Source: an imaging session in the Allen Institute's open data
# Two modes of visual cortex in a mouse that stopped running before it stopped working

Thirty-six minutes into a visual task, this mouse stopped running. It went on earning water for seven more minutes and then gave up for good, although it later ran again in short bursts. Movement and work are easily confused. Here they came apart, and one hour held all four combinations of running or still, working or not.

The excitatory neurons of upper visual cortex followed the running. While the mouse ran, the best-driven cells answered their pictures strongly and selectively, whether or not the picture still mattered to the animal. While it sat, those answers fell to about a third and the tissue began to pulse about three and a half times a second. The mouse could still do the task with its cortex in that second mode. A further influence was easy to overlook: small shifts of the eye appeared to switch some of the most responsive cells off for many minutes, then on again.

## The circuit and the task

Layer 2/3 of primary visual cortex receives visual input, largely through layer 4, and passes its output to deeper layers and higher visual areas. Its excitatory cells also receive local inhibition and signals about movement and arousal. Here 504 of them were imaged 31 times a second, in one plane 175 µm deep and about 0.4 mm across, in a five-month-old male mouse. They expressed GCaMP6s, a slow calcium indicator that brightens after spikes. The surrounding mesh of axons and dendrites, the neuropil, also glowed and gave a pooled measure of local activity. It began to brighten 50 to 80 ms after an image appeared.

One of eight natural images flashed for 250 ms every 750 ms. The image repeated several times and then changed, and a lick just after the change earned water. Occasionally a flash was omitted. These images were the mouse's second set, already seen in five earlier sessions. Five minutes of blank screen came before and after the task, and a short film ended the session.

In the first 36 minutes the mouse ran during 85% of flashes and caught 129 of 143 changes. In the next seven it caught 19 of the 28 changes that came while it was still, and licked at only about 5% of repeats. In the last 17 it caught none of 98.

Below, a response is the rise in a cell's fluorescence after one flash, as a percentage of resting brightness, allowing for the neuropil and for the fading glow of earlier flashes. All measurements come from this one session. Mechanisms are interpretations, since nothing was manipulated.

## A few cells carry each image

During running, 214 cells (42%) reliably preferred some images, by a margin of at least 2%. Of these, 147 had only one image that drove them above half their best response. Strength was very unequal. Only 41 cells exceeded 10%, and ten cells supplied half of all the variation in response between images.

The other 290 cells were not blind. Most had faint but detectable preferences, and 116 responded repeatably to the film, nearly the same proportion as among the image-selective cells. This is the familiar sparse code of layer 2/3. Most likely each cell needs a particular feature in a particular place, and eight pictures offer few chances of a good match.

## Running sets response strength, and working adds little to it

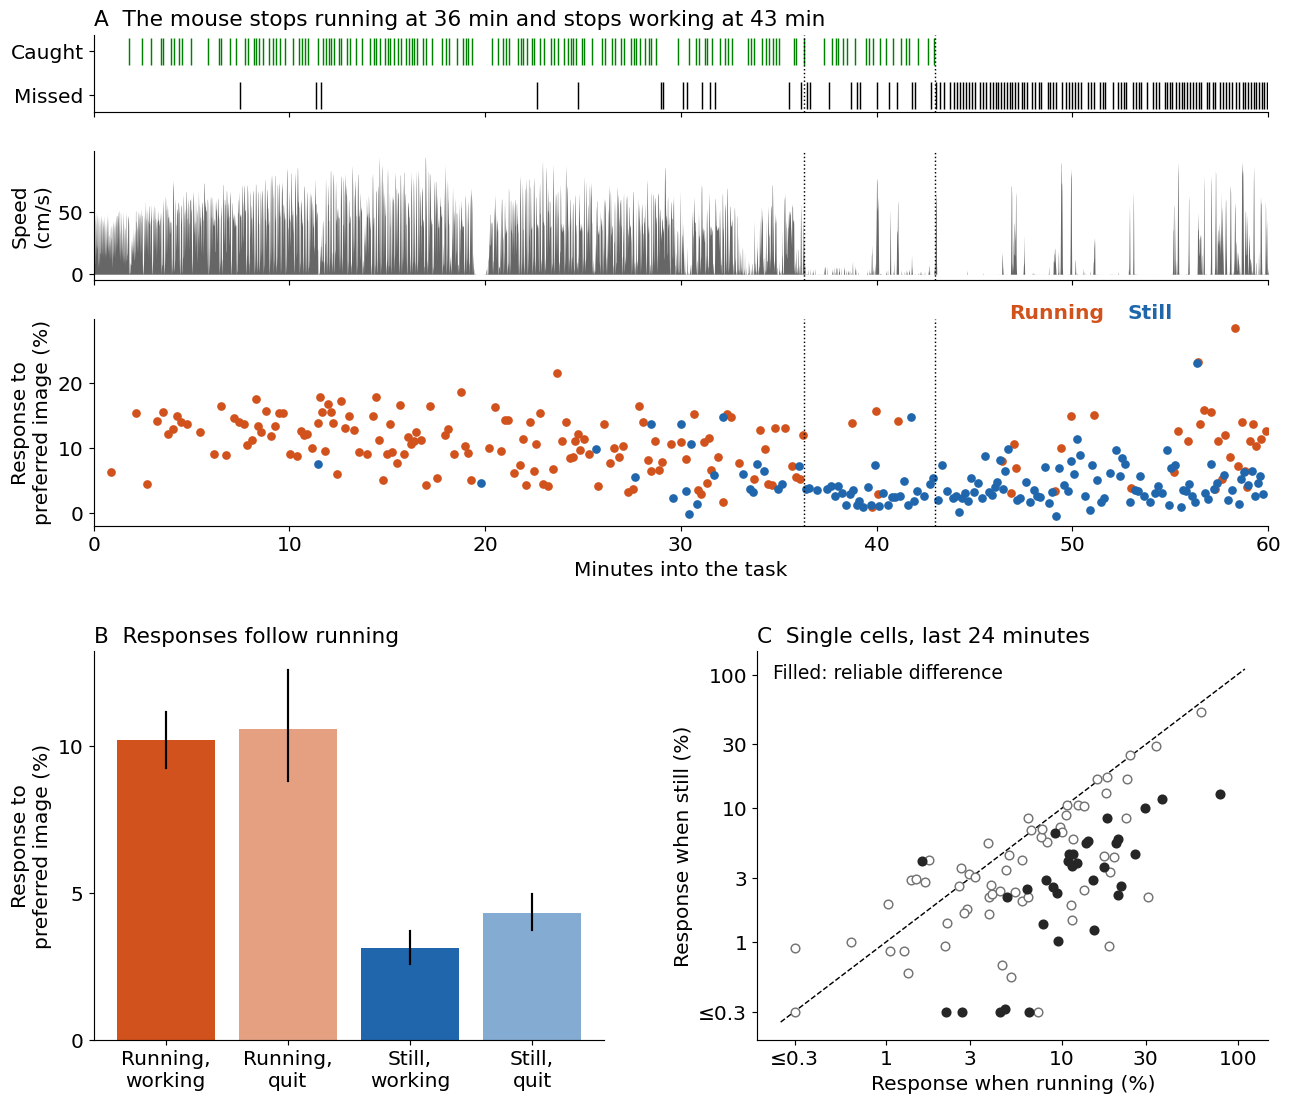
About 105 well-driven cells answered repeats of their preferred image with an average of 10.3% while the mouse ran and worked. They gave 10.6% when it ran after quitting. They gave 2.9% when it worked sitting still, and 4.1% when it sat after quitting (panel B, with 95% intervals). Averaged over all 504 cells and all images, stillness halved the response. Responses during running had already sagged from about 12% to 8% before the mouse stopped. Their recovery in the last running bouts rules out bleaching or fatigue as the cause of the fall in stillness (panel A).

Running acted almost as a switch. Responses were 9.3% at speeds of 5 to 20 cm/s and only 11.1% above 55 cm/s. The pupil widened during running, but at matched pupil size the cells still gave 10.7% running and 4.5% still. At matched eye position they gave 8.7% and 3.6%. Nor were these cells' responses merely delayed in stillness, because a more than twofold difference remained over the whole flash cycle.

Stillness turned cells down unequally, but hardly ever up. Many cells grew stronger or weaker over the hour, so panel C compares the two states within the last 24 minutes. Among 95 cells, 50 lost more than half their response in stillness and 26 lost more than three quarters. Thirty-two were reliably weaker and only one reliably stronger, no more than chance would give. Across the session most cells, 78%, kept their favourite image in both states. State therefore changed how loudly cells spoke more than what they preferred.

Running is well known to boost visual responses in this area. One proposed route is that VIP interneurons silence somatostatin interneurons and so release the excitatory cells. That account is disputed, because both kinds of interneuron can become more active during running (Pakan and colleagues, 2016, eLife). This session cannot identify the route. It does show that the boost needed no interest in the task, and that the task did not need the boost. The still mouse missed more and was slower, with a median reaction time of 579 ms against 429 ms. But in its last eight minutes of running it had already slowed to 521 ms and caught only 22 of 30 changes. Fading thirst is thus at least as likely a cause as weaker cortical drive.

## In stillness the tissue rings at 3.4 Hz

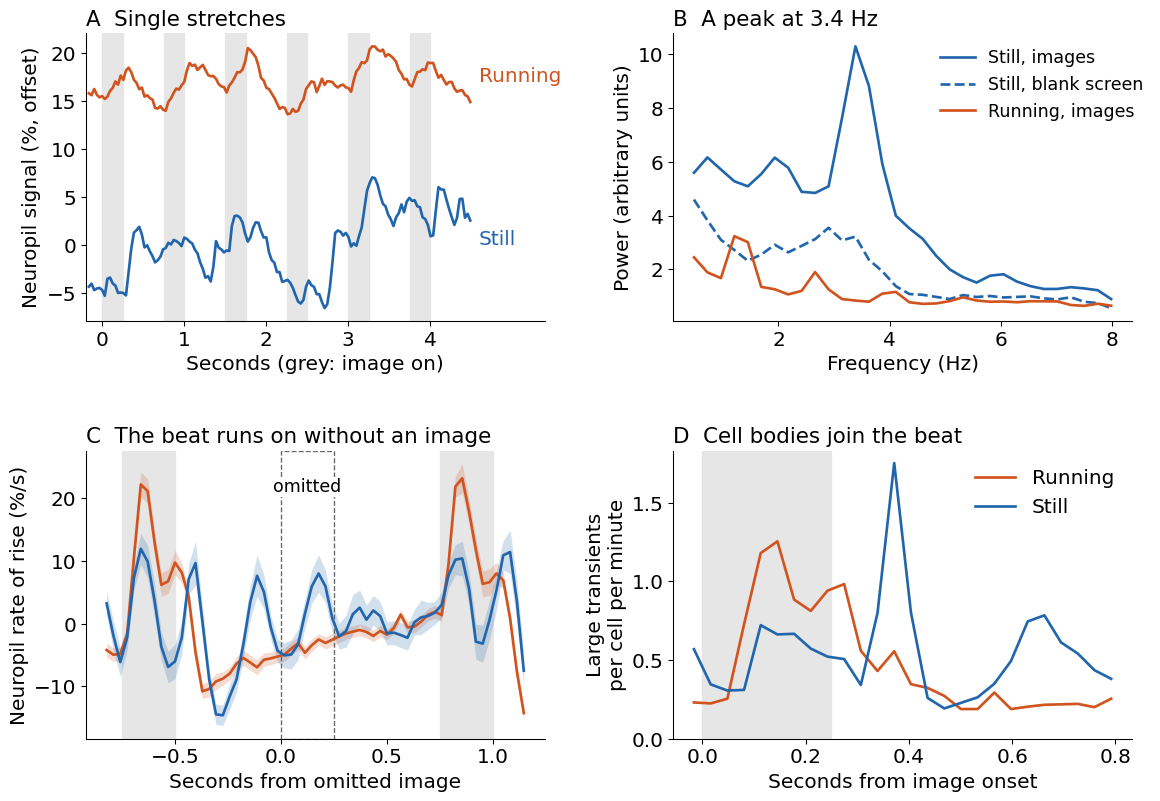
During running the neuropil rose with each flash and decayed smoothly between flashes. During stillness it pulsed, with a peak frequency of 3.4 Hz (panel A shows a strongly rhythmic stretch). Leaving aside the average flash response, power between 3 and 4.5 Hz was seven times that during running (panel B). It was about the same whether the still mouse was working or had quit, and it collapsed in the late running bouts. The pulses were shared across the field, with correlations of 0.62 to 0.75 between its corners. Brain movement is an unlikely source, since movement at these frequencies was smaller in stillness.

The flashes fed the rhythm and set its timing. It had three times more power during images than on a blank screen. Beats fell about 0.1, 0.35 and 0.65 seconds after each onset. The first two came a tenth of a second after the image appeared and vanished. The last arose late in the blank gap, with no such trigger.

Omitted flashes suggest that the tissue keeps its own time (panel C). Across 48 omissions in stillness, a modest extra beat appeared with nothing on the screen, and then the timing dissolved. This could be mistaken for a prediction of the missing image. But it came later than a visual response would have, and 0.29 seconds after the preceding beat, about one period of the rhythm. During running there was no such beat, and only nine cells increased their activity during omissions.

Cell bodies took part, sparsely (panel D). In the gaps, large calcium transients were about six times more frequent on beats than between them, yet a typical beat brought one in only two of the 504 cells. While an image was on, 53% of the transients in selective cells came from cells preferring that image, against 12% by chance. On the beat just after it vanished, only 17% did.

That second beat nevertheless described the picture, in a code of its own. On its own it identified the image on 56% of flashes, against 70% for an equally brief stretch after onset. A readout fitted to the onset managed only 20% on it. The beat is therefore no echo, and is probably largely a response to the image's disappearance.

A 3 to 5 Hz rhythm is known from electrical recordings in mouse visual cortex, where it has been tied to the loop with the thalamus (Nestvogel and McCormick, 2022, Neuron). Familiar stimuli can induce a similar oscillation (Gao, Lim and Chubykin, 2021, Journal of Neuroscience). A plausible guess is that each flash here strikes a thalamocortical loop that rings most freely when the animal is at rest.

Such oscillations have been reported to reduce visual responsiveness (Einstein and colleagues, 2017, Journal of Neuroscience), but here they did not account for the weak responses. Within 1.5 seconds of a halt, responses were already down to 3.1%. The rhythm built up more slowly, its amplitude growing from 0.44% in that first interval to 0.70% beyond twelve seconds. Within stillness, a stronger rhythm before a flash went with, if anything, a slightly larger response (correlation about 0.1). Low gain and ringing seem to be two separate consequences of stopping.

## Reading a still cortex takes five times as many cells

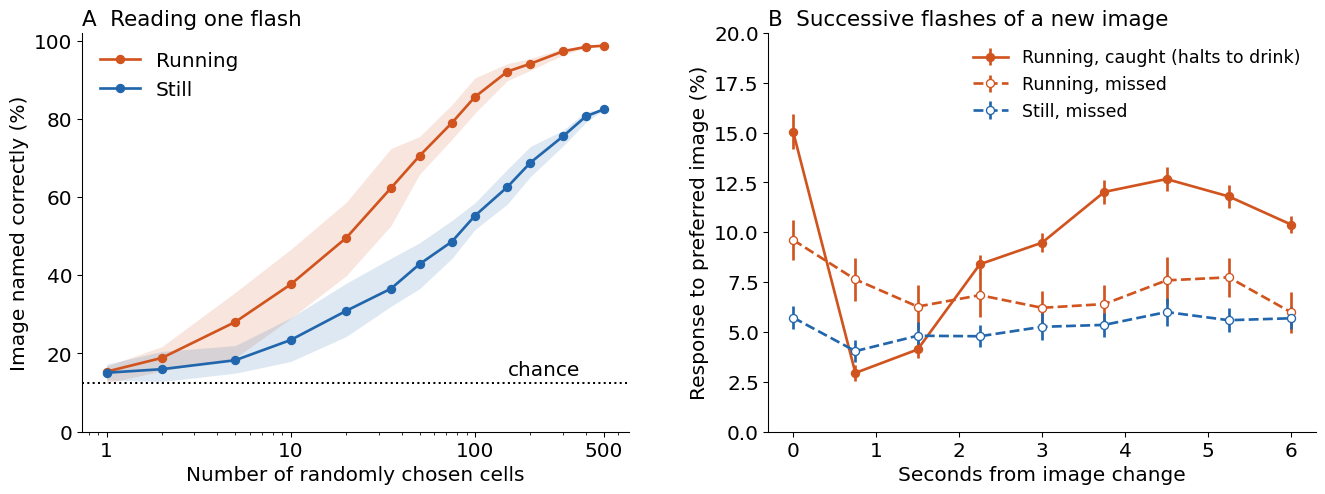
During running, the whole population identified the image on 99% of single flashes, judged on trials the readout had not seen. Chance is 12.5%. In stillness it managed 83%. Reaching 80% took about 80 randomly chosen cells during running and about 390 in stillness (panel A). Just eight well-chosen cells, one per image, reached 84% during running and 61% in stillness.

A readout fitted to the early running period still scored 96% when the mouse ran after quitting, but only 57% when it sat. The cells also carried the state itself, less sharply than the image. Fifty cells ranked a running flash correctly against a still one 68% of the time, and all 504 did so 85% of the time.

Losing the image was not why the running mouse failed. On all 32 changes it missed while running, either in the first phase or after quitting, the population identified the new image correctly. Quitting presumably happened downstream, where a visual signal is turned into a lick. The cost of stillness probably comes from the weaker responses rather than the beats, since accuracy was the same whether the rhythm was weak or strong. The cell counts include imaging noise, so the brain may manage with fewer.

## A new image gets a bonus, and halting to drink then turns the cells down

A changed image drove the cells about 40 to 50% harder than a repeated one. The figures were 14.5% against 10.3% in the running, working mouse, and 5.5% against 3.8% in the still mouse. Of 119 well-driven cells, 40 reliably favoured the change and eight favoured the repeats. Depression of recently used synapses could produce this bonus, and has been proposed as the memory that solves this task (Hu and colleagues, 2021, PLoS Computational Biology).

What followed a caught change looks like dramatic adaptation (panel B above). The response fell from 15.0% to 2.9% on the very next flash. But it then climbed back to 12.7% within 4.5 seconds, although the same image kept repeating. Over those moments the mouse braked from 37 to 1 cm/s, drank, and sped up to 45 cm/s. When a running mouse missed the change and kept moving, the response slipped only from 9.6% to 7.6%. When the mouse was already still, it fell by a third whether or not water came. Most of the plunge therefore probably belongs to the halt. The circuit dropped into low gain as the mouse stopped and recovered as it set off.

Two results leave room for an effect of engagement on the change response. The bonus during running shrank from 55% in the first 18 minutes to 28% in the next 18. On the 19 running changes after the mouse quit it was undetectable in these cells, though still present in the neuropil. Also, the 13 changes missed during the early running period evoked smaller responses than the caught ones. Seven of those misses involved the same image, however. With image, time, speed and gaze allowed for, the difference held in the neuropil but was no longer reliable in the cells. The bonus also survived in the still mouse after it quit, so it cannot depend wholly on the task.

## The eye switches cells off and on

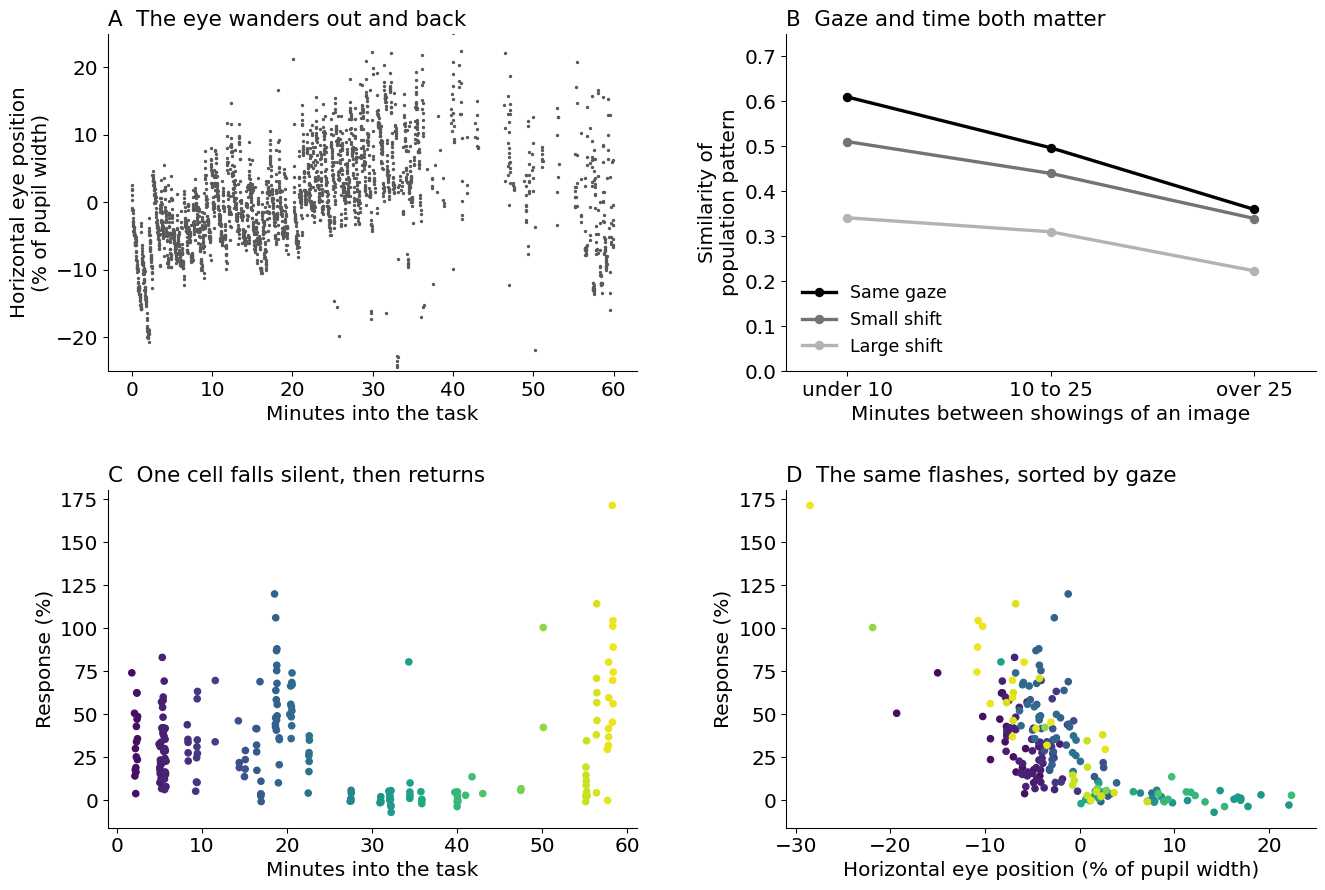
The head was fixed, but the eye was not. Its average horizontal position during running crept sideways by about an eighth of a pupil's width over 40 minutes and later came back, with quicker shifts riding on top (panel A).

Some cells followed it dramatically. One clear case answered its preferred image with 37% in the first 21 minutes, 4% between minutes 26 and 43, and 46% at the end, always during running (panel C). Arranged by eye position, the early and late flashes fall along one steep curve (panel D, where colour marks time). The cell had apparently kept its selectivity while the eye looked elsewhere.

Among 92 strongly driven cells, eye position predicted a median 14% of the flash-to-flash variation during running. Speed and pupil size together predicted 2%. Thirty cells clearly grew stronger as the eye moved one way, and thirty grew weaker. A cell's dependence on gaze over seconds closely matched its dependence over the hour (correlation 0.83 across cells), so this was not a coincidence of two slow trends.

The probable mechanism is simple: turning the eye slides the picture across each receptive field. A signal about eye position itself should push a cell the same way for every image. Instead, of 55 cells driven by two images, only 24 leaned the same way for both, about what chance would give.

Behaviour is known to mimic drift in neural codes (Sadeh and Clopath, 2022, eLife), but gaze explained only a small part of the slow change here (panel B). Among well-driven cells, two showings of an image within ten minutes evoked patterns that correlated at 0.61 when gaze matched, and at 0.34 when it differed by more than a tenth of a pupil's width. With gaze matched, a gap of over 25 minutes also lowered the correlation, to 0.36. That remainder could be habituation or a real reshuffling of responses. It could also be a shifting focal plane, since the tissue slid 32 µm sideways during the session.

## Blank-screen activity resembles the gaps more than the images

Running did not simply excite these cells. On the first blank screen, with the mouse running, a cell produced on average 0.10 large transients per minute. On the second, with the mouse still, it produced 0.38. Much of that rise may reflect the hour between them, since half a minute of running on the second screen gave about 0.3. With images on, the overall rates were similar, 0.57 in early running and 0.53 in stillness. Running appears to concentrate activity on the stimulus without raising the background.

The cells most active on the second blank screen tended to be those that fired in the gaps between flashes during stillness (rank correlation 0.60). They were less closely related to the cells that fired during the images in that same still period (about 0.4), and less again to those that images drove during running (0.2 to 0.3). The population patterns that distinguish the eight images held 24% of the variation in activity while the mouse ran in the task. On the blank screen they held under 3%, barely more than independent cells would give. There, cells that preferred the same image correlated only about 0.003 more than other pairs, far from a replay of the pictures.

Position said little about function. Cells within 50 µm of each other shared a favourite image 15% of the time, against 14% by chance. Their trial-to-trial fluctuations correlated at 0.04 within 25 µm and at 0.006 beyond 100 µm, and the short-range excess may partly be light leaking between neighbours. Cells with different preferences are thus thoroughly intermingled, while the rhythm of stillness spans them all.

## How far this reaches

This is one plane in one mouse, and the period of still, successful work lasted only seven minutes. Running here stands for everything that accompanies it, including forms of arousal that the pupil does not capture. Related indicator-expressing mouse lines can show epileptiform discharges (Steinmetz and colleagues, 2017, eNeuro). The beats here were small, typically about 3% in the neuropil, and depended on state like the known rhythm, but no electrical recording confirms that they were normal.

Within those limits, these cells' answer to a repeated picture depended on whether the mouse was running and where its eye pointed, and surprisingly little on whether it was still doing the task.

